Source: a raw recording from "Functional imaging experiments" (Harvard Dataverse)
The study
Two-photon imaging of one mushroom body output neuron type (MBON03, MBON04 or MBON22) in each of 27 tethered adult Drosophila, in five 5-min trials: alone, second fly out of sight in a waiting room, second fly just let in, and 1 h and 2 h later. The alone trial is the control.

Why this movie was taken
It is trial 3 of 5 for one female, group-housed (inferred from "gro"), head-fixed on an air-supported ball; the second fly has just been let into the arena. MBON03 (MBON-beta'2mp) neurites express GCaMP6s and tdTomato. Three panels show one field: top, green, GCaMP6s (calcium); middle, GCaMP6s dF/F, black (0 or less) through purple and orange to pale yellow (1.5 or more), F0 being each pixel's 20th percentile in this movie; bottom, magenta, tdTomato, a calcium-insensitive structural marker. Single plane, 0.311 µm/pixel, orientation unknown; 300 frames 1 s apart, each a mean of 8 raw frames, rigidly aligned and smoothed. Focal drift, deformation and bleaching are uncorrected, so changes shared with tdTomato may not be calcium. The authors excluded the first minute because laser onset appeared to affect fluorescence. No timed stimulus; walking and encounters are not shown.

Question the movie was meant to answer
Does calcium in MBON03 neurites change during the 5 min after a second fly is let in, and if so where and when, beyond changes shared with tdTomato?

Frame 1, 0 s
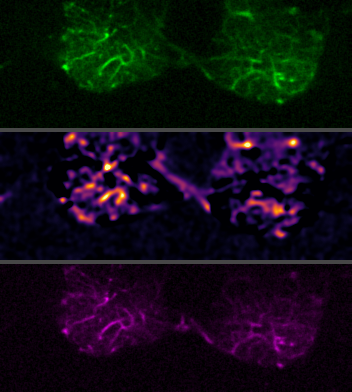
MBON03 is a mushroom body output neuron, with one cell per hemisphere. Its dendrites collect acetylcholine from α'/β' Kenyon cells in the β'2mp compartment opposite its cell body, and its main glutamatergic axon runs to the crepine and superior medial protocerebrum, with a minor branch to the other hemisphere (PMC4273437). In other work, dopamine neurons of the PAM cluster adjust these Kenyon cell synapses. Activating MBON03 together with neighbouring glutamatergic MBONs drove avoidance, but drivers labelling fewer of these cell types did not (PMC4273436). The second fly's odour, sight or touch could alter this output, which GCaMP6s would report as slow calcium changes.

Here MBON03 neurites form two roughly symmetric arbors, probably one dendrite per hemisphere, each with thick branches in a finer mesh. Thin processes join them and probably cross the midline, as expected of cells whose dendrites lie opposite their cell bodies. One plane cannot separate dendrite from axon.

GCaMP6s averages roughly 1.4 to 1.6 times its low level across the mesh of both arbors, while tdTomato is only slightly raised or unchanged, so calcium may be high, or laser onset may raise the signal. dF/F is patchy, but many strong patches lie on branches that tdTomato also shows sharply, as a plane different from the one that set F0 would produce. The patchwork therefore cannot tell uniform from local excitation, and no response to the second fly can be inferred yet.

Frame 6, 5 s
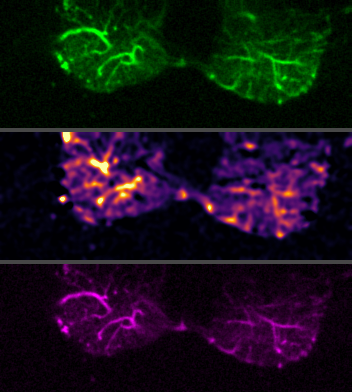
MBON03's GCaMP6s rises by about a tenth in both arbors within the first second while tdTomato stays flat, then changes little until 4 s. Laser onset could do this as readily as calcium. Between 3 and 5 s the brain shifts through the focal plane: a thick curved branch appears in one arbor and a long branch in the other, equally sharp in GCaMP6s and calcium-insensitive tdTomato. Neurites cannot grow that fast, so this is existing anatomy coming into focus. Walking, proboscis or abdominal movement can displace the brain in a tethered fly, but none is visible here.

The brightest dF/F along these branches therefore cannot be read as calcium. The fine mesh is no safer. dF/F now lies above baseline across most of both arbors, but the tdTomato mesh brightens with it, by about 8% in the curved-branch arbor and 17% in its partner, at least as much as GCaMP6s (about 5 and 12%). The spread of signal through the mesh is thus explained by the new plane and gives no evidence of a calcium rise at this step.

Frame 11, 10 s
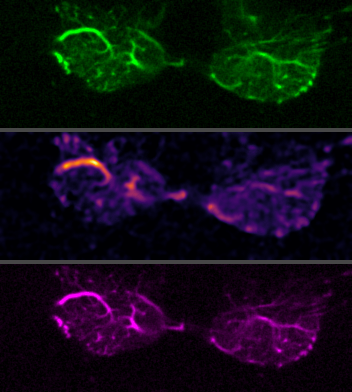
MBON03's GCaMP6s signal falls gradually between 6 and 10 s, after one more abrupt focal shift between 5 and 6 s replaces parts of the branch pattern in both arbors and both channels. dF/F then fades through the mesh of both arbors and along the thick curved branch, while tdTomato on that branch stays bright and its mesh shows no matching loss. Focus alone therefore explains this decline less well than the earlier jumps, although slower drift continues as some small branches sharpen and others fade.

A bilateral fall over several seconds would fit calcium relaxing from an elevated state, perhaps as Kenyon cell drive declines. Faster bleaching of GCaMP6s than tdTomato, or settling after laser onset, would look similar. The crossing process also loses its GCaMP6s continuity, but tdTomato there is too weak to tell calcium from focus. Nothing yet ties the fall to the second fly.

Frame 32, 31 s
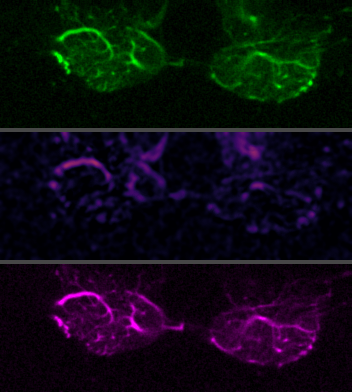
MBON03 calcium probably fluctuates over seconds here, partly independently in the two arbors. In the arbor with the thick curved branch, GCaMP6s across the mesh strengthens by nearly a quarter to 14 s, nears baseline by 20 s, then recovers to a second peak at 25 s while the other arbor stays low. That other arbor rises broadly at 28 s, and by 31 s both meshes are near baseline.

The brain shifts through focus at 25 to 26 s, but then holds one plane. The opposite arbor's GCaMP6s jumps about 14% between 27 and 28 s with tdTomato almost unchanged, so this onset is probably calcium, as is the fall to 31 s. If each arbor belongs mainly to one hemisphere's MBON03, unequal Kenyon cell drive or local dendritic input could explain the asymmetry.

These rebounds show that steady bleaching or laser settling cannot account for the whole course of the signal. At 31 s, neurites beyond the mesh keep some GCaMP6s signal, but tdTomato there is too faint to exclude focus. Without encounter timing, and still within the excluded minute, these could be spontaneous.

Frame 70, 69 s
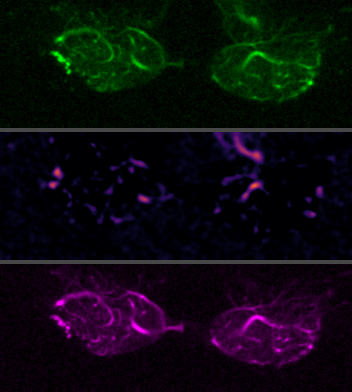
MBON03's two arbors first fall silent together and then appear to vary separately in calcium. From 31 to 35 s GCaMP6s drops about 17% in both meshes with tdTomato down only 2%, reaching the lowest level so far, and by 38 s it has rebounded by 23 to 32%. A shared pause in Kenyon cell drive would fit, although settling after laser onset could add to the fall.

The brain moves back and forth between nearby planes: tdTomato shows the thick curved branch fully at 31, 37, 50 and 63 s, whereas its tip and a wedge-shaped branch dominate at 44 and 69 s, with 56 to 57 s close to that plane. Hot spots return at the same sites in these latter frames, so they mostly report position, perhaps through body movement.

The mesh of the curved-branch arbor begins to rise from 52 s, before the displacement at 56 s, while the other stays low. From 59 to 63 s the pattern reverses with little change in tdTomato: the first falls 14% as the second rises 17%. Unequal Kenyon cell input could explain this alternation. By 69 s both meshes lie largely at or below baseline.

The neurite beyond the other arbor stays bright at 69 s, but it looked similar at 44 s and tdTomato is nearly absent there, so sustained axonal calcium cannot be inferred. The excluded minute has passed without an identifiable social response.

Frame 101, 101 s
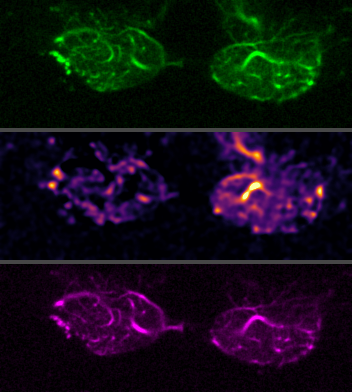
Both MBON03 arbors now enter the clearest calcium rise since the first minute, and the arbor opposite the curved branch is ahead. Between 97 and 101 s its mesh GCaMP6s climbs by nearly 60%, while tdTomato brightens by only about 9% after a slight shift at 99 s, so focus explains little of this. The hottest spots, on its bent branch, were already above baseline at 90 and 96 s, so part of their signal is position. The neurite beyond this arbor rises too, as expected if excitation spreads through one cell, but it was also bright at 69 s over a quiet mesh. Its very dim tdTomato roughly doubles as well, so movement or spill-over of GCaMP6s signal cannot be excluded there.

The curved-branch arbor looks weak and patchy in dF/F because in this plane most of its mesh starts below F0; its GCaMP6s actually gains nearly half by 101 s. Its own mesh rise at 71 to 74 s accompanied a focal change and faded by 79 s, when GCaMP6s lost about 15% and tdTomato 6%, so that earlier event was partly position.

A burst of Kenyon cell drive reaching both hemispheres, slightly earlier on one side, would fit. It falls outside the excluded minute, but without encounter timing it could be social, locomotor or spontaneous.

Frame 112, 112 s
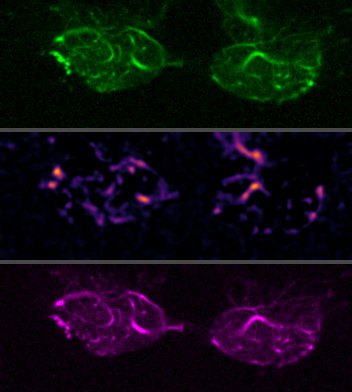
MBON03 calcium peaks in the second arbor and then subsides in both over these 11 s. By 103 s the arbor that led at 101 s has already dimmed about 10%, just as the curved-branch arbor gains another quarter with tdTomato steady. That second peak is the larger of the two, about 85% above the level at 97 s, so the pair peaks about 2 s apart. Both meshes then fade, with a slight shared rebound at 106 to 107 s, and are largely at or below baseline by 112 s. tdTomato loses only 3 to 5% over that fall against 20 to 25% for GCaMP6s, so focus or shared bleaching explains little of it. GCaMP6s usually decays within a few seconds, so the longer, stepped decline suggests that Kenyon cell drive continued in weaker bursts. The offset peaks fit partly separate input to each hemisphere.

The bent branch and peripheral spots stay above baseline over a quiet mesh, so that remainder is probably position, while the part they lost was probably calcium. The neurite beyond this arbor is brightest at 107 s, after the mesh peak. However, both meshes and the bent branch rebound with it, so a second weak pulse or slight movement explains this better than delayed axonal calcium. A transient this brief shows no sustained response to the second fly.

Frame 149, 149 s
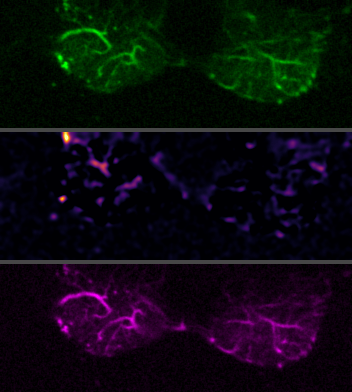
MBON03 calcium continues in brief bouts, and both arbors surge again at 130 to 131 s. Both meshes are low at 124 s. By 131 s GCaMP6s has gained about 44% in the arbor that led at 101 s, along with the neurite beyond it, and about 35% in the curved-branch arbor. By 137 s both have fallen. The weaker rises at 118 and 142 s are larger in the curved-branch arbor. tdTomato keeps nearly the same plane from 112 to 143 s, with its mesh varying by 7 to 8% around the two later rises, so these are mostly calcium with a small positional share, driven by repeated and partly unequal Kenyon cell bursts.

The neurite nearly vanishes in dF/F at 124 s and peaks with its mesh at 131 s, as calcium spreading through one cell would. Its dim tdTomato also rises by more than half, however, so it remains less secure than the mesh. The bent branch also dims at 124 s, so its signal at 112 s was not only position.

At 148 to 149 s both channels show that focus has jumped back to the thick curved branch, so the loss of dF/F cannot be read as silencing. Recurrence fits spontaneous or behaviour-linked bursts as well as social input.

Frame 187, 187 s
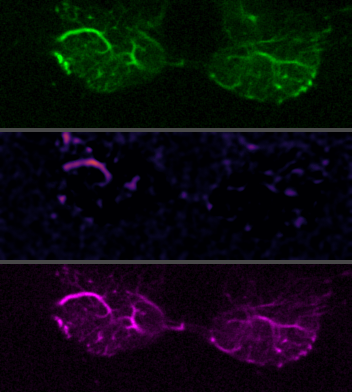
MBON03 calcium drops to a lower level with three brief transients, one led by the arbor opposite the curved-branch arbor and two shared by both. Just after the focal jump, with the plane held, the opposite arbor gains about a quarter in GCaMP6s from 149 to 151 s while its partner gains under a tenth, and the rise is gone by 156 s. Both meshes lie near baseline from 156 to 162 s. From 166 to 170 s both rise, the curved-branch arbor by about 28% and the other by 14%, and both subside by 174 s. At 182 s both peak again, 22 to 25% above 178 s, including streaks at the opposite arbor's edge, and are quiet by 187 s. tdTomato mesh varies by only 2 to 3% across these events, so they are probably small calcium transients.

The curved-branch arbor seems to join in only weakly in dF/F because most of its mesh lies below F0 in this plane. The curved branch itself stays bright in tdTomato throughout, so its persistent dF/F is probably mostly position.

Weak, intermittent Kenyon cell drive, usually reaching both hemispheres, would fit. Compared with 101 and 131 s, there is no sign of activity building after the second fly's entry.

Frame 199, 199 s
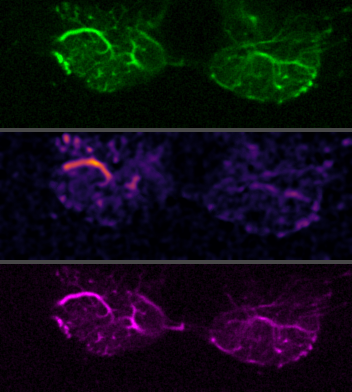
MBON03 calcium rises in both arbors from 196 to 199 s, starting together and then diverging. Between 196 and 197 s GCaMP6s gains about 15% in the curved-branch arbor and 18% in its partner with tdTomato unchanged. By 199 s the curved-branch arbor has climbed on to 26% above its starting level, extending into the haze toward the midline, while the other has levelled off. dF/F shows the curved-branch mesh late because most of it starts below F0. tdTomato keeps nearly the same pattern and brightness, so this is probably calcium. A Kenyon cell burst that reaches both hemispheres together but lasts longer on one side would fit.

An earlier rise at 191 to 192 s, about 20% in the curved-branch arbor and half that in the other, is less secure: the curved branch loses dF/F and tdTomato branches shift, so a brief focal movement contributes. The curved branch is already bright at 195 s over a quiet mesh, so its gain is probably mostly position.

The curved-branch arbor therefore responds well in this plane. The opposite arbor's rise remains well below those at 101 and 131 s, and there is no sign of a sustained social response.

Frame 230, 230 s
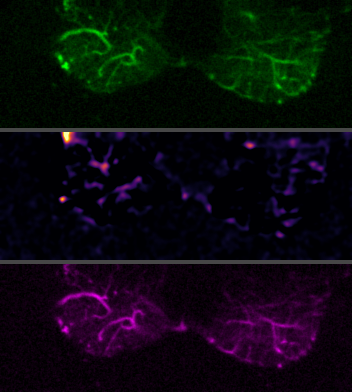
MBON03's curved-branch arbor stays active to 204 s, about a third above its level at 196 s at its peak, while its partner fades. The opposite arbor then fires a transient of its own at 220 s, so its modest responses since 155 s did not mean that bleaching or lasting suppression had silenced it. Its mesh is near baseline from 215 to 218 s. At 219 s the brain is briefly displaced, exchanging branch shapes in both channels, and at 220 s, with the earlier branch pattern largely restored, GCaMP6s is about 31% above 215 s almost uniformly across the arbor and in the neurites beyond it. The tdTomato mesh is up by only about 3%, and GCaMP6s gains another 17% from 219 to 220 s with no tdTomato gain, so the rise is probably calcium that begins during a movement. By 225 s it has gone. A short, synchronized burst of Kenyon cell input could fill one cell's dendrites this way, perhaps linked to whatever moved the brain.

The curved-branch arbor gains only about 13% at 220 s, partly matched by tdTomato, again suggesting partly separate drive.

By 230 s both channels show different branches in both arbors, so the scattered hot spots and dark gaps mainly reflect brain movement. Without encounter timing the transient cannot be assigned to the second fly.

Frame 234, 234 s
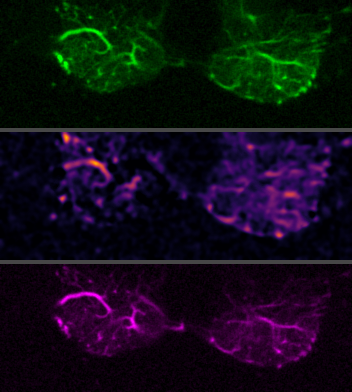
The MBON03 arbor opposite the curved branch starts another calcium rise only about 14 s after its 220 s transient. A focal jump between 230 and 231 s exchanges branches in both channels, but tdTomato then holds nearly the same pattern and brightness while GCaMP6s climbs each second, by about 9% at 232 s, 21% at 233 s and 39% at 234 s, across almost the whole arbor and the neurites beyond it.

GCaMP6s usually responds faster than this, so a ramp of about 3 s suggests Kenyon cell input that builds or repeats. The halves nearer to and farther from the midline climb together, as expected of synaptic drive spread across one dendrite; the brighter spots in the outer half were partly there at 231 s and may reflect position.

The curved branch regains dF/F together with tdTomato at 231 s, which is positional. Its mesh stays flat until 233 s and then gains about 15% in one second with tdTomato unchanged, so the curved-branch arbor probably joins late with a smaller calcium rise. The asymmetry in size and timing persists, with no evidence yet linking it to the second fly.

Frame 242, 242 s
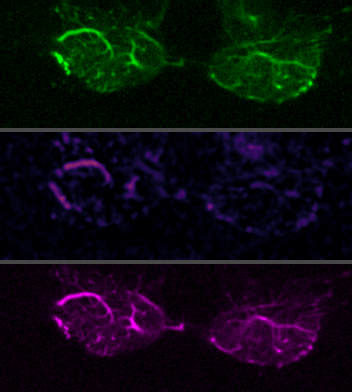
The MBON03 calcium rise that began at 232 s peaks at 234 to 235 s and then subsides, leaving both meshes near baseline by 242 s. In the arbor opposite the curved branch, GCaMP6s holds almost arbor-wide to 235 s and has already weakened by 237 s, while tdTomato stays essentially unchanged, so the start of the fall is probably calcium. From 238 to 239 s branches change shape in both channels, so focus contributes to the later loss. A decay over several seconds fits Kenyon cell input tapering off rather than stopping abruptly.

The curved-branch arbor joins in briefly: its mesh gains spots at 235 s and loses them by 237 s with tdTomato steady. The curved branch dims too, so its dF/F then was partly calcium on top of position, which supports the small rise suspected at 234 s.

A patch on the neurites beyond the opposite arbor outlasts its mesh, perhaps as lingering axonal calcium, but weak tdTomato there cannot exclude focus. The bout again ends without a sustained response.

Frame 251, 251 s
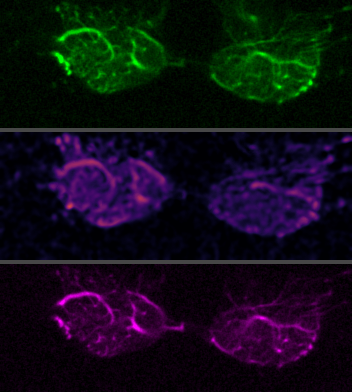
MBON03's two arbors both fire a calcium transient by 251 s, and the curved-branch arbor dominates, as it did at 103 s but this time from the onset. Both meshes stay at or below baseline from 245 to 249 s. Within about a second, from 250 to 251 s, GCaMP6s rises by about 42% across the whole curved-branch arbor and by 17% across the other, while tdTomato keeps nearly the same pattern and brightens by only 8% and 3%. A focal change reshapes the wedge-shaped branch around 248 to 249 s, before the rise, so focus explains little of it. The curved branch had been losing dF/F and regains it with the mesh, so part of that gain is probably calcium.

This near-simultaneous onset fits a Kenyon cell burst shared by both hemispheres but unequal in strength, so the earlier lead of the opposite arbor is no fixed bias.

The patch beyond the opposite arbor brightens at 243 s over a quiet mesh, yet stays dim at 251 s, which weakens my suggestion of lingering axonal calcium. Whether the second fly triggered the transient remains unknown.

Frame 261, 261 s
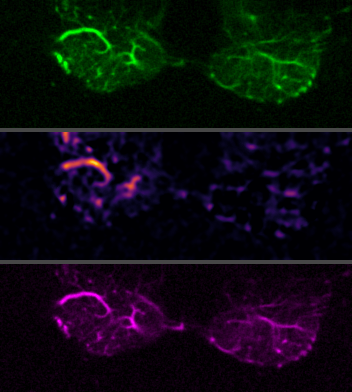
The curved-branch MBON03 arbor holds its calcium rise longer than its partner, then gives a weaker second pulse largely alone. Both meshes peak at 252 s, the curved-branch arbor about 63% and its partner about 29% above 250 s. The first is still clearly raised at 254 s, when the opposite arbor is already fading; by 256 s both have dropped. The wedge-shaped branch changes form in tdTomato over these seconds, so focal drift contributes to the peak and to this fall.

The second pulse is better controlled: from 256 to 261 s tdTomato keeps nearly the same pattern, while GCaMP6s in the curved-branch mesh recovers by about 7% at 257 to 258 s and falls close to baseline by 261 s. The other arbor stays patchy and low. A brief further Kenyon cell burst, biased to one hemisphere, would fit.

The curved branch stays bright over the quiet mesh, so its dF/F is again mostly position, although its slight dimming at 261 s probably includes calcium. The bout ends within about 10 s, without a sustained response to the second fly.

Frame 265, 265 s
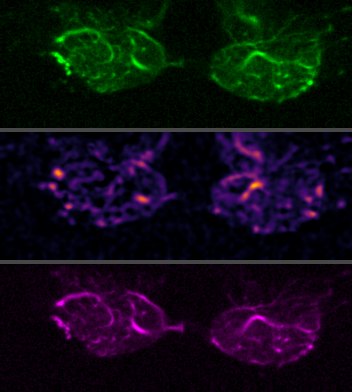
Both MBON03 arbors go quiet by 263 s and then begin a new calcium rise, led again by the arbor opposite the curved branch. At 264 s GCaMP6s lifts almost uniformly across that arbor's mesh and the neurites beyond it, by about 17%, while the curved-branch mesh gains about half as much. tdTomato shows only a small branch shift and about 1% mesh gain, so this onset is probably calcium, consistent with Kenyon cell input reaching one hemisphere's MBON03 more strongly.

By 265 s both meshes are higher still, but the brain has also moved: in both channels the curved branch thins, the wedge-shaped branch becomes an arc and the opposite arbor's bent branch changes shape. The hottest spots on these branches therefore mostly report position. In this last second tdTomato mesh brightens by 5 to 8%, nearly as much as GCaMP6s (9 to 11%), so the added step is mostly movement. The calcium evidence rests on the rise at 264 s, and the curved-branch arbor's share at 265 s is uncertain. Body movement could accompany both the displacement and the input, but no behaviour is visible to test this.

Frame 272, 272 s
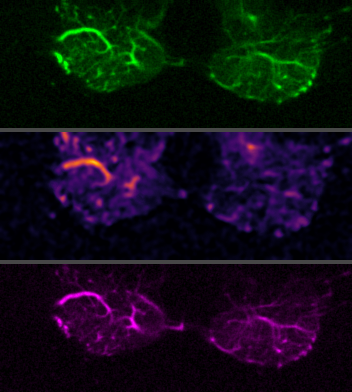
Both MBON03 arbors complete the calcium transient that began at 264 s, fall quiet, then start another by 272 s. The arbor opposite the curved branch again leads: its mesh GCaMP6s is raised almost uniformly at 266 s, and the curved-branch mesh catches up at 267 s. This supports a real calcium contribution to that second arbor's rise, which was uncertain at 265 s, although the curved branch also thickens in tdTomato. Both meshes are low by 269 s and stay so to 271 s without a comparable tdTomato loss, so Kenyon cell drive probably stopped abruptly.

At 272 s GCaMP6s jumps within about a second across the whole curved-branch arbor and more weakly across its partner. The curved and wedge-shaped branches sharpen slightly in tdTomato, so their hot signal is partly position, but the diffuse mesh rise has no matching tdTomato gain. The stronger side thus switches between consecutive bouts only seconds apart, as expected of shared bursts with varying hemispheric bias. Their link to the second fly remains untested.

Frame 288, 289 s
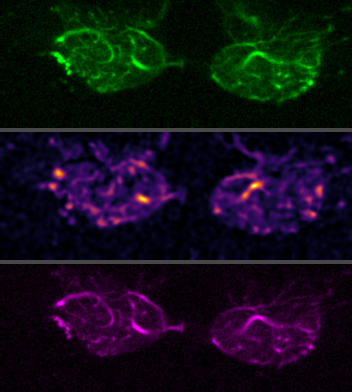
Both MBON03 arbors fire another strong calcium bout between low points at 274 and 286 s, and dominance again passes from one arbor to the other. At 277 s GCaMP6s is raised across both meshes, by about 33% in the arbor opposite the curved branch and 25% in its partner, though a small shift in tdTomato branches adds some uncertainty. At 279 s the curved-branch arbor peaks as the stronger, about 42% above 274 s; by 284 s its mesh is quiet while its partner stays modestly raised.

tdTomato holds nearly the same plane at 275, 280, 284 and 286 s, so this rise and fall is probably calcium, including the curved branch's high signal at 280 s. The dF/F left on that branch over a quiet mesh is mostly position. Kenyon cell bursts shared by both hemispheres but unequal in strength and duration would explain the sequence.

The next rise starts in the curved-branch arbor alone: from 286 to 287 s its mesh gains about 16% and stays raised at 288 s, with tdTomato up only 2 to 5%, while the other arbor falls slightly. At 289 s branches are exchanged in both channels, so the new hot spots and the further mesh gain then partly report brain movement. Bouts have come closer together since about 250 s, but a link to the second fly cannot be tested here.

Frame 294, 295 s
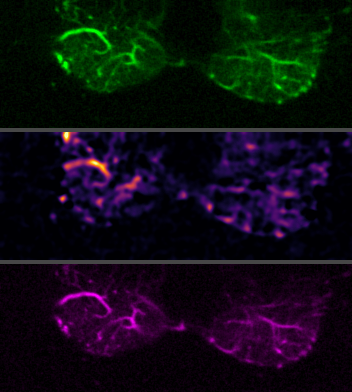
The MBON03 bout that began in the curved-branch arbor at 287 s now spreads to its partner, which becomes the stronger before both fade by 295 s. Between 289 and 290 s the opposite arbor's mesh GCaMP6s gains about 14% almost arbor-wide while tdTomato holds the same branches and rises only 2%, so this gain is probably calcium; part of the larger step at 289 s was movement. It stays raised through 292 s. The curved-branch arbor, already raised, gains nothing from 289 to 290 s, dips at 291 s with a focal shift and regains about 9% at 292 s. A Kenyon cell burst that reaches one hemisphere about 2 s before the other, and more strongly in the second, would fit.

From 291 s the brain drifts through focus: the curved branch thickens and the wedge-shaped branch becomes forked in both channels, so their dF/F is mostly position, and the weaker arbor's course is less certain. Both meshes weaken from 293 s and are patchy at 295 s, the opposite arbor having lost about 17% and its partner 7% against 1 to 3% in tdTomato, so falling calcium probably adds to the focal change.

The trial thus nears its end with recurrent, brief bouts rather than sustained elevation. Only comparison with the alone trial could show whether the second fly changed their frequency.

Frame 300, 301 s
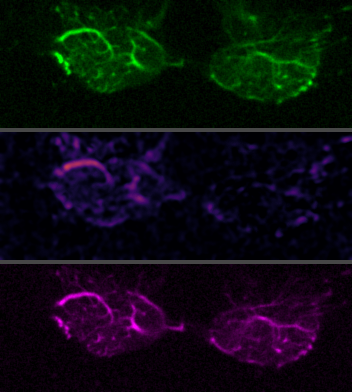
MBON03 ends the trial quiet after one last, brief calcium pulse, carried almost entirely by the curved-branch arbor. Between 295 and 296 s GCaMP6s rises across that arbor's mesh and into the crossing process, while its partner barely gains and tdTomato keeps the same branches at similar brightness. The bout I described as fading by 295 s therefore had a further, one-sided pulse, probably another Kenyon cell burst biased to one hemisphere. The curved and forked branches brighten with the mesh, so that gain is probably calcium on top of position.

The mesh weakens by 297 s, before an obvious focal change, so at least the start of the fall is probably calcium. From 298 to 300 s the forked branch becomes a wedge in both channels, so focus contributes to the later loss. By 301 s both meshes are near or below baseline, although tdTomato remains bright. The recording thus shows recurrent transients, without sustained elevation attributable to the second fly.

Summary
MBON03 collects Kenyon cell input in β'2mp and, from other work, carries it as glutamatergic output to protocerebral targets. Its two arbors, probably one per hemisphere, showed recurrent calcium transients lasting seconds rather than sustained elevation. The first minute fluctuated but was confounded by focal jumps (3 to 6 s) and possible laser onset; both arbors then reached a shared trough at 35 s. A large bout followed at 101 s in the arbor opposite the curved branch and at 103 s in the curved-branch arbor, and another in both at 131 s. Smaller transients came at 118, 142, 151, 170, 182, 192 and 197 to 204 s, most of them in both arbors. The opposite arbor led at 220 and 234 s, the curved-branch arbor at 251 to 252 s. Bouts then followed at 264 to 267, 272, 277 to 281, 287 to 293 and 296 s, with dominance switching between arbors, and the trial ended quiet. Bursts of Kenyon cell drive, largely shared but unequal between hemispheres, probably explain this, but that input was not imaged. Brain movement repeatedly exchanged branches in both channels, so many branch hot spots report position.

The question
The movie answers this partly. MBON03 calcium probably does change beyond tdTomato: mesh GCaMP6s rises by 15 to 85% at 97 to 103, 124 to 131, 149 to 151, 231 to 234, 250 to 252, 271 to 272 and 295 to 296 s, while tdTomato mesh changes by 1 to 14%. Dendrites and axons cannot be separated, and the neurites beyond the mesh are less secure because their dim tdTomato rises with GCaMP6s. Frames at 0 to 6, 56 to 58, 148, 219, 230, 265 and 289 s are confounded by focus. Nothing here requires the second fly. The same fly's alone and out-of-sight trials show similar transients: after the first minute each arbor has 12 to 14 rises of at least 15% there and 13 to 17 here, peaking at about 1.4 to 1.6 times the low level in all three trials. The alone trial also starts high and falls within the first half minute. Without encounter timing, no transient can be assigned to the second fly.

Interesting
1. The two arbors mostly rise and fall together (correlation about 0.8), but their peaks can differ by 2 s and in size (101 and 103 s, 277 to 284 s, 287 to 290 s, 296 s). Hemispheres may receive shared Kenyon cell drive of unequal strength, perhaps linked to turning or one-sided sensory input. I am fairly confident of the asymmetry, not of its cause. Volumetric imaging of both arbors with Kenyon cell calcium and ball rotation would test it.

2. Bouts are stronger and closer together after about 250 s. Each arbor has four rises of at least 25% in the last 50 s, against none to two in each earlier 50 s and one or two in the same period of the two control trials; mean mesh GCaMP6s there is about 1.2 to 1.3 times the low level, against 1.06 to 1.15 in controls. This could mean rising arousal, locomotion or delayed social engagement; in other work, drivers that include MBON03 suppress sleep when activated (PMC4273436). Confidence is low because this is one fly and one trial of each kind. The remaining flies, with encounter timing, would test it.

3. Some rises coincide with brain displacement (219 to 220, 265, 289 s), whereas others (250 to 251, 271 to 272, 295 to 296 s) begin with the plane held. Across the twelve largest displacements after the first minute, the opposite arbor's GCaMP6s to tdTomato ratio rises by about 12% on average, more than at random times, while the curved-branch arbor's does not clearly change. Body movement might accompany some Kenyon cell input, or displacement might mimic it. Confidence is low. Synchronized behaviour video and a calcium-insensitive green control would separate these.

